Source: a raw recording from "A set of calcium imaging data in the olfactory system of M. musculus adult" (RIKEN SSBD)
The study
Two-photon GCaMP imaging of the living adult mouse olfactory system, from sensory neurons and their axon terminals to mitral/tufted cells. The collection compares activity during nasal airflow (natural breathing, artificial sniffing or continuous flow) and during odors at several dilutions.

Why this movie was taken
It is one of a series of short scans of the dorsal olfactory bulb in an anesthetized mouse, showing GCaMP3 in mitral/tufted cell dendrites in glomeruli. No odor is listed; airflow condition and sniff times are unknown. Both panels show the same 509 x 56 µm strip, 0.66 µm per pixel after 3x enlargement. Top: lightly smoothed fluorescence, gray, fixed contrast. Bottom: dF/F against the whole-movie mean, 5 µm blur: black no change, red +12%, yellow +32%, white +60% or more, blue -10%, cyan -20%. There are 120 frames, 0.061 s apart, 0.0 to 7.3 s. Without motion or bleaching correction, drift can look like signal; the mean is not a resting baseline, and the unsubtracted detector offset affects dF/F size.

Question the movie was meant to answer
Without a listed odor, does calcium in mitral/tufted cell dendrites change over time, and if so, where and with what timing?

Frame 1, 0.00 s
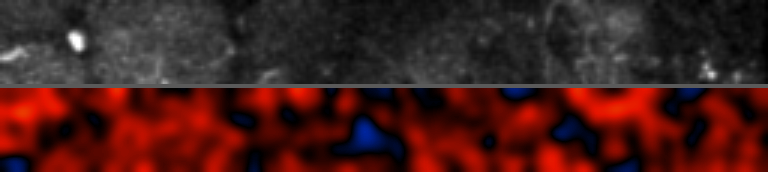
Mitral and tufted cells, the output neurons of the olfactory bulb, gather their input here: each mitral cell, and most tufted cells, send an apical dendritic tuft into one glomerulus, where axons of sensory neurons expressing the same odorant receptor release glutamate onto it. Periglomerular and short-axon cells shape that drive. When the tufts depolarize, calcium enters through voltage-gated channels and NMDA receptors, and GCaMP3 brightens, then fades over hundreds of milliseconds. From other work, airflow alone can drive this circuit, because some sensory neurons respond to mechanical pressure and inhalation paces their input [PMC7378796]. The scan therefore asks whether tufts fluctuate without a listed odor, and whether glomeruli do so together.

Labelled dendrites fill broad patches of finely textured neuropil, probably several neighbouring glomeruli, separated by darker gaps that may hold vessels or unlabelled cells. The largest well-bounded patch is about 85 µm wide, close to the typical size of one mouse glomerulus [PMC12686850]. A compact bright body about 12 µm across could be a strongly labelled soma; brightness alone does not make it active.

Most of the neuropil starts modestly above its movie-long mean, roughly 3-10%, most clearly in the patches near the two ends and in the large patch, with scattered spots below. Calcium may be elevated from a preceding inhalation, but later bleaching would also make a first frame look high, so one frame cannot establish activity.

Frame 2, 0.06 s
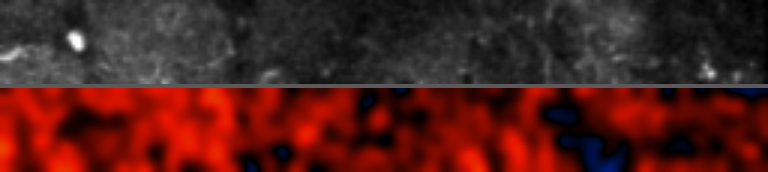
Tuft calcium may be starting to rise in the large neuropil patch beside the compact bright body, where mean dF/F climbs from about 6% to 9% within one frame, reaching 13% in places. A rise of this speed is plausible for GCaMP3 reporting a burst of glutamate input, and a shift shared across one patch is what tufts driven by the same sensory axons would give. It is only a few percent, though, so it needs to persist before it counts as a response.

The finer mottling mostly rearranges: the central dip disappears, while a new dip appears in the patch toward the opposite end, whose first-frame elevation weakens. Dendritic calcium would not clear that fast through GCaMP3's slow decay, so much of this is probably photon noise. The compact body stays near its own mean, giving no sign that it is active.

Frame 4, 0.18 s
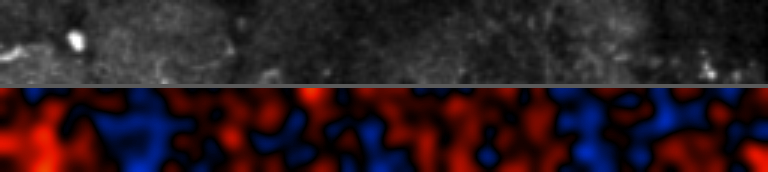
The tufts do not sustain the rise at 0.06 s, so that hint was at most a brief swing and not the onset of a lasting response. In the large patch beside the compact bright body, dF/F slips first on the side nearest that body, then by 0.18 s much of that side sits a few percent below the mean and the rest close to it. Neuropil in the middle and far patches also sinks into a mix of weak positive and negative spots.

Such a widespread loss could be glomeruli relaxing together after a shared input, such as the end of an inhalation. The fall of about 10% in 0.12 s is brisk for GCaMP3, which releases calcium with a half-time of about 130 ms at body temperature [PMC4630588], but possible if calcium was well above rest beforehand. Noise, slight axial motion with breathing or heartbeat, or a shift in overall brightness may also contribute. Dendrites show no obvious sideways displacement.

Neuropil at the edge beyond the bright body remains roughly 6-10% up across all three frames, making it the steadiest local elevation so far, though not yet a timed response.

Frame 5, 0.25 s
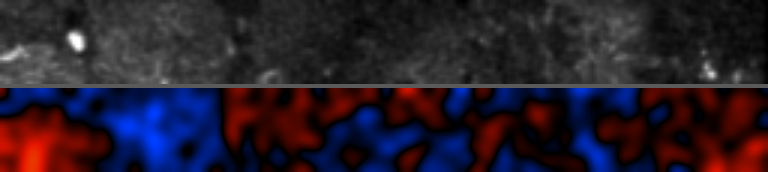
The tufts in the large patch beside the compact bright body now fall together: nearly the whole patch lies below its mean, mostly by 3-9%, including the far side that was still near or slightly above it at 0.18 s. The low zone ends abruptly at the patch's far border, and the neighbouring neuropil stays slightly positive. Mitral and tufted dendrites sharing one glomerulus would change as such a unit, probably as sensory glutamate input wanes and calcium is cleared. Local inhibition could add to this, but falling below the movie mean does not show it, since that mean may include later activity.

This border argues against the overall brightness shift considered at 0.18 s as the main cause here; slight axial motion remains possible, although the dendrites keep their positions.

Neuropil at the edge beyond the bright body stays roughly 10% up in its lower part, to 15% in places, so the two regions are diverging. The middle and far neuropil still shows only shifting weak mottling.

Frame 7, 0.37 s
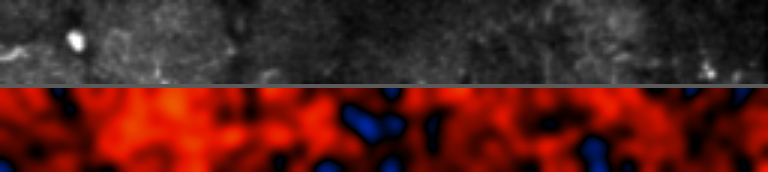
Dendritic tufts in several glomeruli probably gain calcium together here, consistent with a shared sensory input such as an inhalation, though no sniff record confirms it. At 0.31 s both the large patch and its neighbour across the far border are already rising, to means of about 4% and 7%. By 0.37 s nearly all of the large patch reaches about 7-16%, a swing of some 16% in 0.12 s and the largest so far, while the neighbour stays near 7%. Much of the far neuropil climbs by a few percent, while a small middle pocket stays slightly below its mean. The glomeruli therefore differ more in the size of their gain than in its onset, which could reflect differing receptor input.

The lower edge neuropil drops from about 9% at 0.25 s to about 3%, so calling it the steadiest elevation no longer holds. This opposite change argues against uniform brightening. Fine processes in the large patch change slightly in appearance, so axial motion remains possible; persistence and slow decay would favour calcium.

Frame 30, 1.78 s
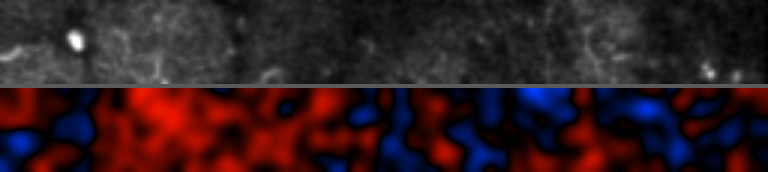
Tufts in the large patch beside the compact bright body now take part in a clear rhythm, probably paced by sensory input that arrives with each inhalation. The patch peaks at 0.67, 1.04, 1.41 and 1.78 s, only some 4-6% above its mean each time, with troughs between. In the latest cycle it falls from about 5% up at 1.41-1.0 cycle earlier to about 6% below at 1.59 s, stays low at 1.66 s, then climbs back to about 6% above at 1.78 s. One cycle takes about 0.36 s, within the 2-4 breaths per second of anesthetized rodents [PMC7378796].

The trough spans most middle and far neuropil too, but the recovery is selective: the large patch is ahead at 1.72 s, its neighbour across the border follows and is still up at 1.84 s, and far neuropil stays mixed. Glomeruli may differ in input strength.

A fall of about 11% in 0.18 s spans more than one GCaMP3 half-time, so calcium decay can explain it if calcium was raised beforehand. Axial motion in step with breathing remains an alternative, even though the dendrites hold their lateral positions. The compact body shows no clear response.

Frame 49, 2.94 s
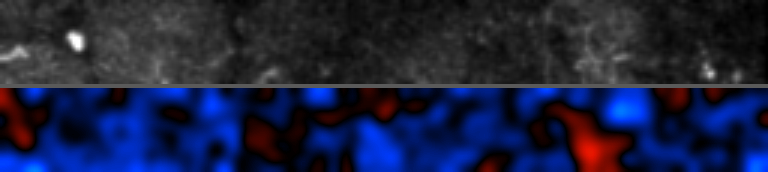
Neighbouring glomeruli now diverge. The large patch keeps its rhythm on a sinking level, with peaks near 2.15, 2.45 and 2.82 s that barely pass its mean, and reaches about 12% below at 2.70 s, 16% in places, its deepest trough so far. It is near its mean again by 2.82 s and about 5% down at 2.94 s, lower than at 1.78 s. Its neighbour across the border stays mostly a few percent up from 1.78 to 2.21 s, to about 8% at 2.15 s, while middle neuropil is mostly low.

Tufts in the far patch with bright branching processes probably gain calcium. Their core rises from near its mean at 2.70 s to about 10-12% up at 2.76-2.88 s and is still about 6% up at 2.94 s as the rise elsewhere fades. That persistence suits GCaMP3, and differing receptor input could explain the split. The large patch's lead at 1.78 s was therefore not a fixed order.

A fine process in the large patch fades at the trough and returns on recovery, and the far rise centres on branches that also stand out more then. The large patch's process, however, follows the neuropil around it, so this does not by itself show a focus change. Breathing could still move tissue through focus as well as pace sensory input.

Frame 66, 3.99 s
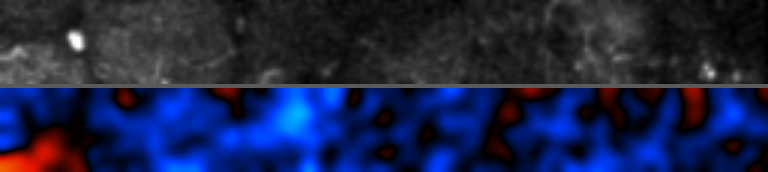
Tufts in the edge neuropil beyond the compact bright body may carry a slower calcium rise, while the large patch keeps its rhythm. The lowest strip of the edge neuropil, about 5% below its mean at 3.62 s, is about 6% up at 3.68 s, 14% up at 3.86 s with spots to about 25% at 3.80 s, and still about 10% up at 3.99 s while tissue elsewhere sinks. A signal lasting some 0.3 s suits GCaMP3 and could reflect stronger sensory input to one glomerulus. However, a bright process just beside it dims as the strip brightens, and the fine pattern of this edge tissue has changed more than that of other patches, so a local focus shift is a serious rival.

The large patch peaks at 3.13-3.19, 3.49 and 3.80-3.86 s. In the latest cycle it goes from about 7% below its mean at 3.68 s to 4% above at 3.80-3.86 s, then back below by 3.93 s. Its neighbour across the border stays low, falls earlier and is lowest at 3.99 s, about 8% down overall and 15% in its centre. The far patch rises at 3.80 s in different tissue from the branches that led at 2.94 s, so its branches and the rest of the patch can change separately.

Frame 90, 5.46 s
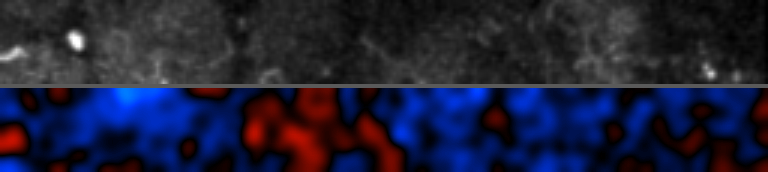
Tufts in the large patch and in its neighbour across the border briefly part company, so the tissue keeps its recurring rhythm but not one shared rise. They rise together at 4.17 s, with the neighbour and the middle neuropil slightly ahead in size. The large patch then sinks to about 9-10% below its mean at 4.36 and 4.72 s, recovers at 4.90-4.97 s, and climbs from about 4% below at 5.09 s to 11% above at 5.21 s, 18% in places, starting along its lower side. It is below again by 5.40 s. The middle neuropil joins that peak, while the neighbour is still about 3% low at 5.21 s and only modestly positive by 5.46 s. Delayed or weaker sensory input to that glomerulus could explain this.

The fall of about 13% in 0.12 s is near the limit for GCaMP3, but possible if calcium never returned to rest between cycles. The large patch brightens and dims almost evenly up to its borders, and its fine process follows the tissue around it; a glomerulus-wide calcium change explains that more simply than tissue moving through focus, although breathing-linked motion is not excluded.

The edge tissue rises again, to about 6-8% at 4.97-5.27 s, now together with its bright process, and has lost most of it by 5.46 s.

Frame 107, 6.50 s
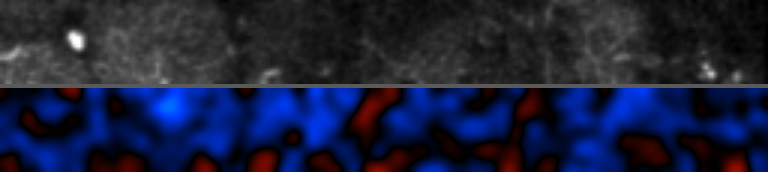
Tufts in the middle neuropil produce the broadest sustained rise so far, probably a calcium gain in one glomerulus. A sharply bounded patch about 70 µm wide climbs from about 3% at 5.83 s to 11-12% at 5.95-6.01 s, with spots near 18%, and still holds about 9% at 6.07 s, when the large patch has already fallen to its mean. The response fills the patch and outlasts the large patch's cycle, as stronger or prolonged sensory input would make it do. A thin process entering this patch has grown brighter since about 3.7 s, so sustained dendritic calcium or slow focal drift may lie beneath the rise.

The large patch keeps its rhythm, with peaks of about 9-10% at 5.58, 5.88-5.95 and 6.26 s. The first also includes middle and far neuropil. After the last, the patch nears its mean by 6.38 s and is about 6% below by 6.44 s. The neighbour across the border stays near its mean through the 6.26 s peak and is lowest, about 7% down, at 6.44 s, which could mean weaker sensory input there.

The patch's lower side rises first and fades first; if those rows are scanned later in each frame, no wave through the tuft is needed to explain it. The fall of about 16% in 0.18 s spans more than one GCaMP3 half-time, so calcium decay remains possible. Breathing-linked motion is not excluded, but would not readily stop at these patch borders.

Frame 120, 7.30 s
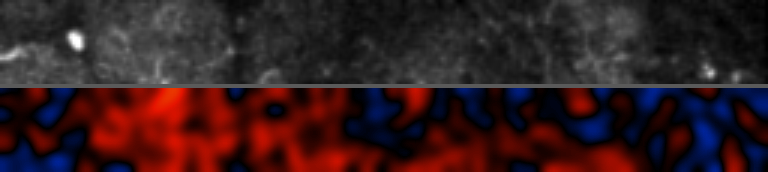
Tufts in the far patch's branching processes probably carry a calcium rise that outlasts the recurring swing. Their core is about 9% above its mean at 6.93 s, peaks at about 14% at 7.05 s, with spots near 25%, and still holds about 7% at 7.17 s, after the large patch has fallen below its mean. That gradual decline suits GCaMP3. The same branches led at 2.76-2.94 s, which makes a locally responsive tuft more plausible. Still, the branches stand out most near the peak and less by 7.30 s, and the lower edge neuropil dips about 8% meanwhile, so slow focal drift or tilt could mimic this.

The large patch sinks to about 9% below its mean at 6.80 s, is about 4% up at 6.93-6.99 s and slightly low at 7.11-7.17 s, then about 7% up at 7.30 s. Its neighbour rises with it this time, so their opposition is not fixed.

The recording thus shows a steady rhythm that differs between patches and slower local rises. Its confinement to patches the size of glomeruli favours airflow-paced calcium, but without a sniff record or motion reference breathing-linked motion cannot be excluded.

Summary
Mitral and tufted cells receive odorant-receptor-specific glutamate input in glomeruli, and GCaMP3 reports the calcium that enters their tufts. Airflow can drive this input without odor [PMC7378796]. Here the large patch beside the compact bright body, about 85 µm wide and so about the size of one glomerulus, rose and fell throughout: peaks came about every 0.35 s (2.9 Hz), with roughly 12% between peak and trough. Slower changes underlay this rhythm: averaged over a cycle, the patch was mostly low from about 2.2 to 4.8 s, apart from a brief return near 3.1-3.5 s, deepest near 2.7 s, then mostly high until about 6.4 s.

Other patches followed unevenly. The middle and far patches shared the rhythm at about half its size, the neighbour across the border weakly, and the lower edge tissue hardly at all. The neighbour opposed the large patch near 5.2-5.5 s but joined it at 0.37, 1.78 and 7.30 s. Longer local rises appeared in the middle patch at 5.88-6.07 s, in the far patch's branches at 2.76-2.94 and 6.93-7.17 s, and in edge tissue at 3.68-3.99 s.

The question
Probably yes. Fluorescence from the dendrites changes over time without a listed odor, most regularly in the large patch. The kymograph through that patch shows the repetition, and 0.25, 1.78, 5.46 and 7.30 s show alternating states and regional differences. Several findings favour calcium over motion: the change is nearly even across the patch and stops at its borders, fine processes follow the tissue around them, and sideways movement stays below about 0.3 µm. Two other scans of the series show a similar rhythm of about 2.9 Hz confined to some patches, with bright processes nearby almost steady. The falls do not rule calcium out, because GCaMP3 releases calcium with a half-time of about 130 ms [PMC4630588]. The rate fits the 2-4 Hz breathing of anesthetized rodents [PMC7378796], so inhalation-paced input is the best guess, but axial motion at the same rate cannot be excluded. The best local candidate for a longer calcium rise is the middle patch at 5.88-6.07 s, followed by the far branches; the edge rise may be a focus shift. Sniff times and motion-corrected imaging with a calcium-insensitive reference are missing. No stimulus-timed response or lasting activation is established.

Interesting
1. The middle patch rises almost as a whole at 5.88-6.07 s and stays up through the large patch's next trough, while a thin process entering it is bright from about 3.7 to 6.5 s. One glomerulus may have received stronger or prolonged input, or focus may have drifted there. Confidence in a neural cause is moderate. Repeat the scan with a calcium-insensitive red marker and recorded sniffing.

2. The large patch carries a slower low-to-high shift beneath its rhythm, visible in the kymograph. Changing breathing depth, anesthetic state or centrifugal input could modulate tuft calcium; focal drift is possible, although the patch's fine pattern hardly changes. Confidence that the shift exists is moderate, that it is neural low to moderate. Record respiration and local field potential over minutes, with volumetric imaging.

3. The large patch and its neighbour sometimes oppose (5.21-5.46 s) and sometimes rise together, and the far patch's branches rise twice on their own. Different sensory drive or inhibition between glomeruli could do this. Confidence is low to moderate. Compare artificial sniffing with continuous flow and occluded nostrils, block GABA receptors, and label single cells to trace their tufts.

